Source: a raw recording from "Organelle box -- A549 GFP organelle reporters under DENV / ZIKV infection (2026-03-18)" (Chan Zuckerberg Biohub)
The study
Live A549 human lung adenocarcinoma cells, each well carrying one GFP-tagged organelle marker, are imaged in 3D every 6 h on a spinning-disk confocal, either uninfected or after dengue or Zika virus is added.

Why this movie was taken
It is one field of many in a systematic collection, not chosen for what it shows. It comes from the Zika virus well D3 (8 fields with this marker); dengue (C3) and uninfected (B3) fields share its layout and fixed contrast. Two grey panels show the same field. Left: GFP-tagged VPS35, a marker for retromer / endosomes, as the archive's maximum projection, which may not span the cells' whole depth; gamma 0.7, and the brightest parts can saturate. Right: label-free phase, one plane. Scale 0.353 µm per pixel. Only 4 frames, at 0, 6, 12 and 18 h after the first; filming began a few hours after virus was added, dose not given. No channel reports which cells are infected. Cells can move, divide or detach unseen between frames. Bleaching, drift and focus are uncorrected; fields of one well may overlap and are not independent replicates.

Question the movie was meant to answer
Do the VPS35 signal, its distribution, or the cells' shape and number change over 18 h in the Zika virus well, and if so how?

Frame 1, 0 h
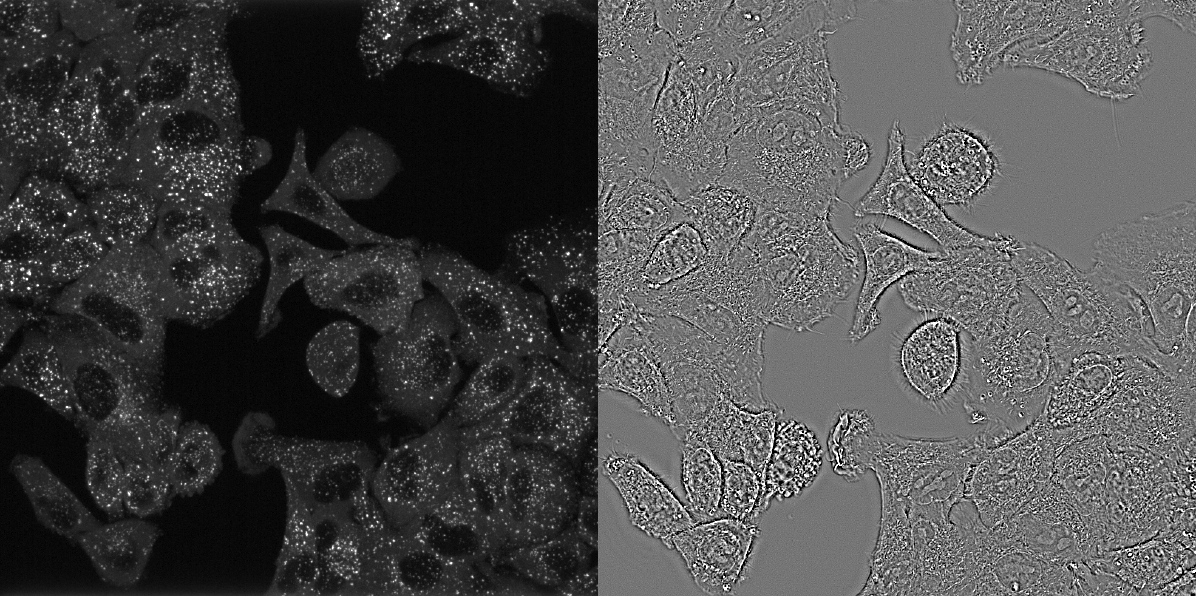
These A549 epithelial cells are sorting cargo through endosomes. VPS35 is the core subunit of retromer, which cycles between cytosol and endosome membranes, where, from other work, Rab7 and SNX3 help recruit it. There it rescues receptors and transporters from lysosomal degradation, returning them to the Golgi or plasma membrane. Zika virus enters by endocytosis, fuses from acidic endosomes and replicates on remodelled ER, so the experiment asks whether infection disturbs this sorting network or the cells themselves.

Retromer now looks well recruited: VPS35 marks many discrete puncta, often denser beside the nucleus, over a weak diffuse signal that is probably the cytosolic pool, while most nuclei stay dark. Cells differ already. Those in the large island carry bright, crowded puncta, whereas two spindly cells and their neighbours at the gap carry smaller, fainter ones, perhaps from differences in tag expression or cell thickness.

Most cells are spread in cohesive islands with open substrate between them. A few are rounded, and the oval one shows scattered puncta without a clear nuclear void, which could mean mitosis or weak adhesion. Virus was added hours earlier, so this is not a pre-infection baseline, and nothing here identifies infected cells.

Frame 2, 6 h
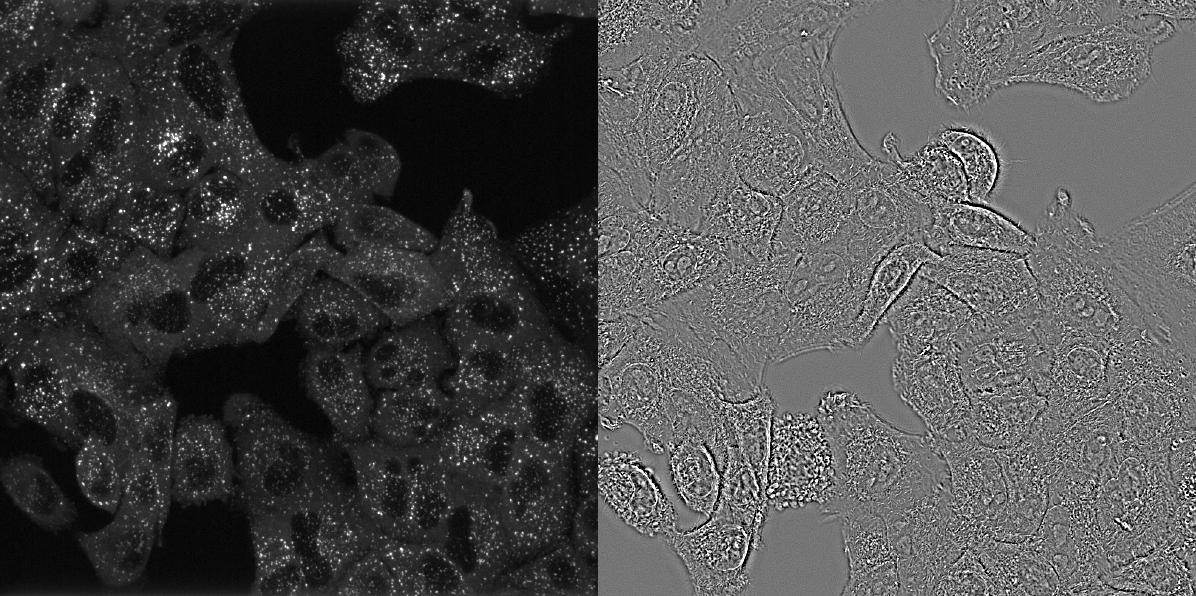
The epithelial islands have spread and joined: the large island pushed a broad sheet into the gap and now touches the cells opposite, with the slender, weakly labelled cells pressed between them. Cells now cover about 80% of the field, up from about 70%. This looks like ordinary A549 migration and cohesion, probably helped by proliferation. Two small cells lie where the isolated oval cell was, and two rounded, overlapping cells replace the single rounded cell at the upper gap. Either pair could be daughters, which would fit mitosis, but no division was captured and neighbours may have moved in.

Retromer remains on endosomes, with VPS35 still in discrete puncta throughout the field at nearly the same density. In the large island its distribution is more uneven: a few cells gather bright puncta beside the nucleus, while the spread cells at the advancing front carry them more sparsely, probably because the cytoplasm has thinned or endosomes have moved along microtubules. Neither pattern specifically indicates infection.

One coarsely granular cell in the lower gap stays compact and attached, perhaps stressed; six hours in this state argues against a normal mitosis. Widespread cell loss is not evident.

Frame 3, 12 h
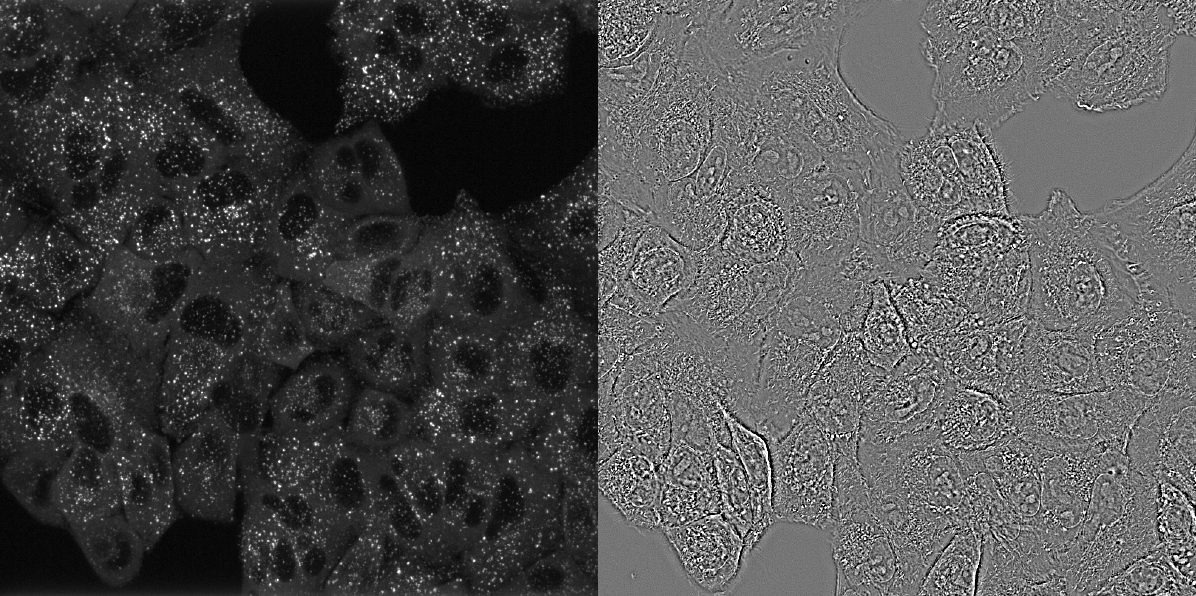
The A549 islands have joined into a nearly continuous sheet covering about 88% of the field: cells spread from several sides to close the central gap, and the upper island now touches the main one. Migration with continuing cell-cell adhesion explains this best, perhaps with some proliferation. The two rounded cells at the upper gap have flattened into one weakly labelled outline with three nuclear voids, so they may be closely apposed, fused, or left multinucleate by failed division. A spread, less granular cell occupies the coarsely granular cell's place; if it is the same cell, it recovered. No widespread rounding or loss is evident, but the slender cell below the upper gap has contracted into a compact oval with few bright puncta. Its brightly hazy neighbour, which had one broad nuclear void, now shows slit-like voids.

Retromer stays on discrete endosomes, but the tight juxtanuclear VPS35 clusters in the large island have loosened, probably through microtubule transport or cell flattening. One cell in that island keeps its fine, hazy VPS35 patch, present since the first frame, now beside a crescent-shaped nucleus. In other work, Zika gathers ER beside the nucleus (PMC10754076), which might press on it, but crowding or the Golgi-centrosome region could too. An uninfected field also contains a cell with a similar hazy patch, so the patch does not identify infection.

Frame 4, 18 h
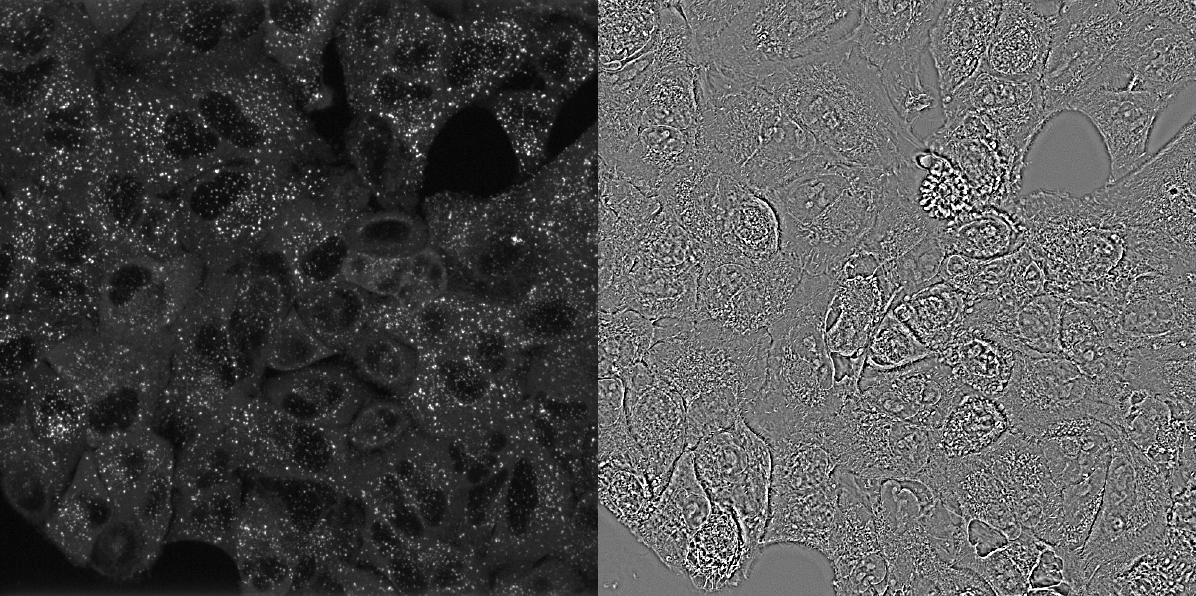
The A549 cells have almost finished closing the sheet, covering about 95% of the field: the upper island met the main one along a broad front, leaving only small holes in the former gap. Migration with maintained adhesion still explains most of this.

Cell states now diverge more, and this is the interval's other main change. Thick, high-contrast cell areas roughly double, from about 8% to 17% of the field. At the closing junction, a rounded, coarsely granular cell with a bleb and weak VPS35 sits beside a weakly labelled cell with one long nuclear void, about where the three-void outline was; blebbing favours early death over mitosis. Another compact, granular cell sits at the lower-left edge, and several central cells have contracted. The same thickening rises in two other fields of the Zika well but not in three uninfected fields, including one similarly covered, so crowding alone is a poor explanation. Infection is plausible but unmarked, and each condition is one well. Widespread loss is still absent.

Most cells keep retromer on scattered endosomes at nearly unchanged density and brightness. A few compact central cells instead show fewer puncta over diffuse VPS35; the oval one already looked so at 12 h. The brightly hazy cell or cell pair now contains several round dark voids, perhaps nuclear lobes or vacuoles. Retromer may have left membranes there, or thicker cytoplasm may raise the haze. Neither global retromer collapse nor a Zika-specific VPS35 change is evident: uninfected fields show overlapping punctum density and brightness.

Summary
Retromer, marked by VPS35, sorts cargo on endosomes and, from other work, spares receptors from lysosomal degradation. It stayed on many discrete puncta in most A549 cells at all four times. Its arrangement varied: several large-island cells gathered bright puncta beside the nucleus at 6 h, and these clusters were mostly looser at 12 and 18 h, probably through microtubule transport or cell flattening.

The clearest change was in the epithelium. Separate islands with open substrate at 0 h spread and joined, covering about 70, 80, 88 and 95% of the field at successive times. Migration with maintained adhesion explains this best, probably with some proliferation, although no division was captured.

Rounded or granular cells appeared at every time, and some positions later held flattened cells, so this state may be reversible. Thick, high-contrast cell areas stayed near 5 to 8% of the field until 12 h, then reached about 17% at 18 h, when one granular cell was blebbing. Some compact central cells had fewer puncta over diffuse VPS35. Widespread detachment was not seen.

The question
Partly answered. Cell shape and coverage changed clearly: the islands became a nearly continuous sheet, then many cells thickened or rounded. Cell number probably rose, but cells also crossed the field edges and were not reliably counted. VPS35 changed modestly. Diffuse signal and overall punctum density held nearly steady, while the brightest puncta became about 20% sparser, mostly by 12 h; bleaching, focus or thinner cells could explain that. Three uninfected fields ranged from a fall of about a quarter to a slight rise, so this is not a Zika signature. Those fields also closed their gaps and held lobed or multinucleate cells. The late thickening did differ: it rose in all three Zika fields examined and in none of the uninfected ones. That is suggestive only. Infection is unmarked, there is no pre-infection frame, each condition is one well, and the uninfected fields began sparser and lack a 6 h image. In other work, wild-type A549 layers kept their confluency for six days after low-dose Zika (PMC7349056).

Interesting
1. One large-island cell keeps a hazy VPS35 patch beside its nucleus, which is crescent-shaped at 12 h and more compact at 18 h. Zika-remodelled ER could displace endosomes and the nucleus, as could the Golgi-centrosome region. A similar patch in an uninfected field keeps confidence low. Test by staining for viral NS3 or double-stranded RNA, ER and Golgi, blinded against uninfected cells.

2. Compact, thick cells increase within the sheet at 18 h, some with diffuse VPS35. They could be infected, extruding, dying, or possibly enclosed by neighbours (entosis); crowding alone fits poorly because a similarly covered uninfected field lacks the rise. The shape change is clear; the cause is not. Test with a viral marker, full z-stacks, a membrane dye, a caspase reporter and imaging every few minutes.

3. At the upper gap, one rounded cell at 0 h was followed by two rounded cells at 6 h, one outline with three nuclear voids at 12 h, and a long-void cell beside a blebbing granular cell at 18 h. This could be a failed or abnormal division followed by death, or unrelated neighbours. Confidence is low because identity was lost between frames. Test with nuclear and membrane markers and continuous lineage tracking.

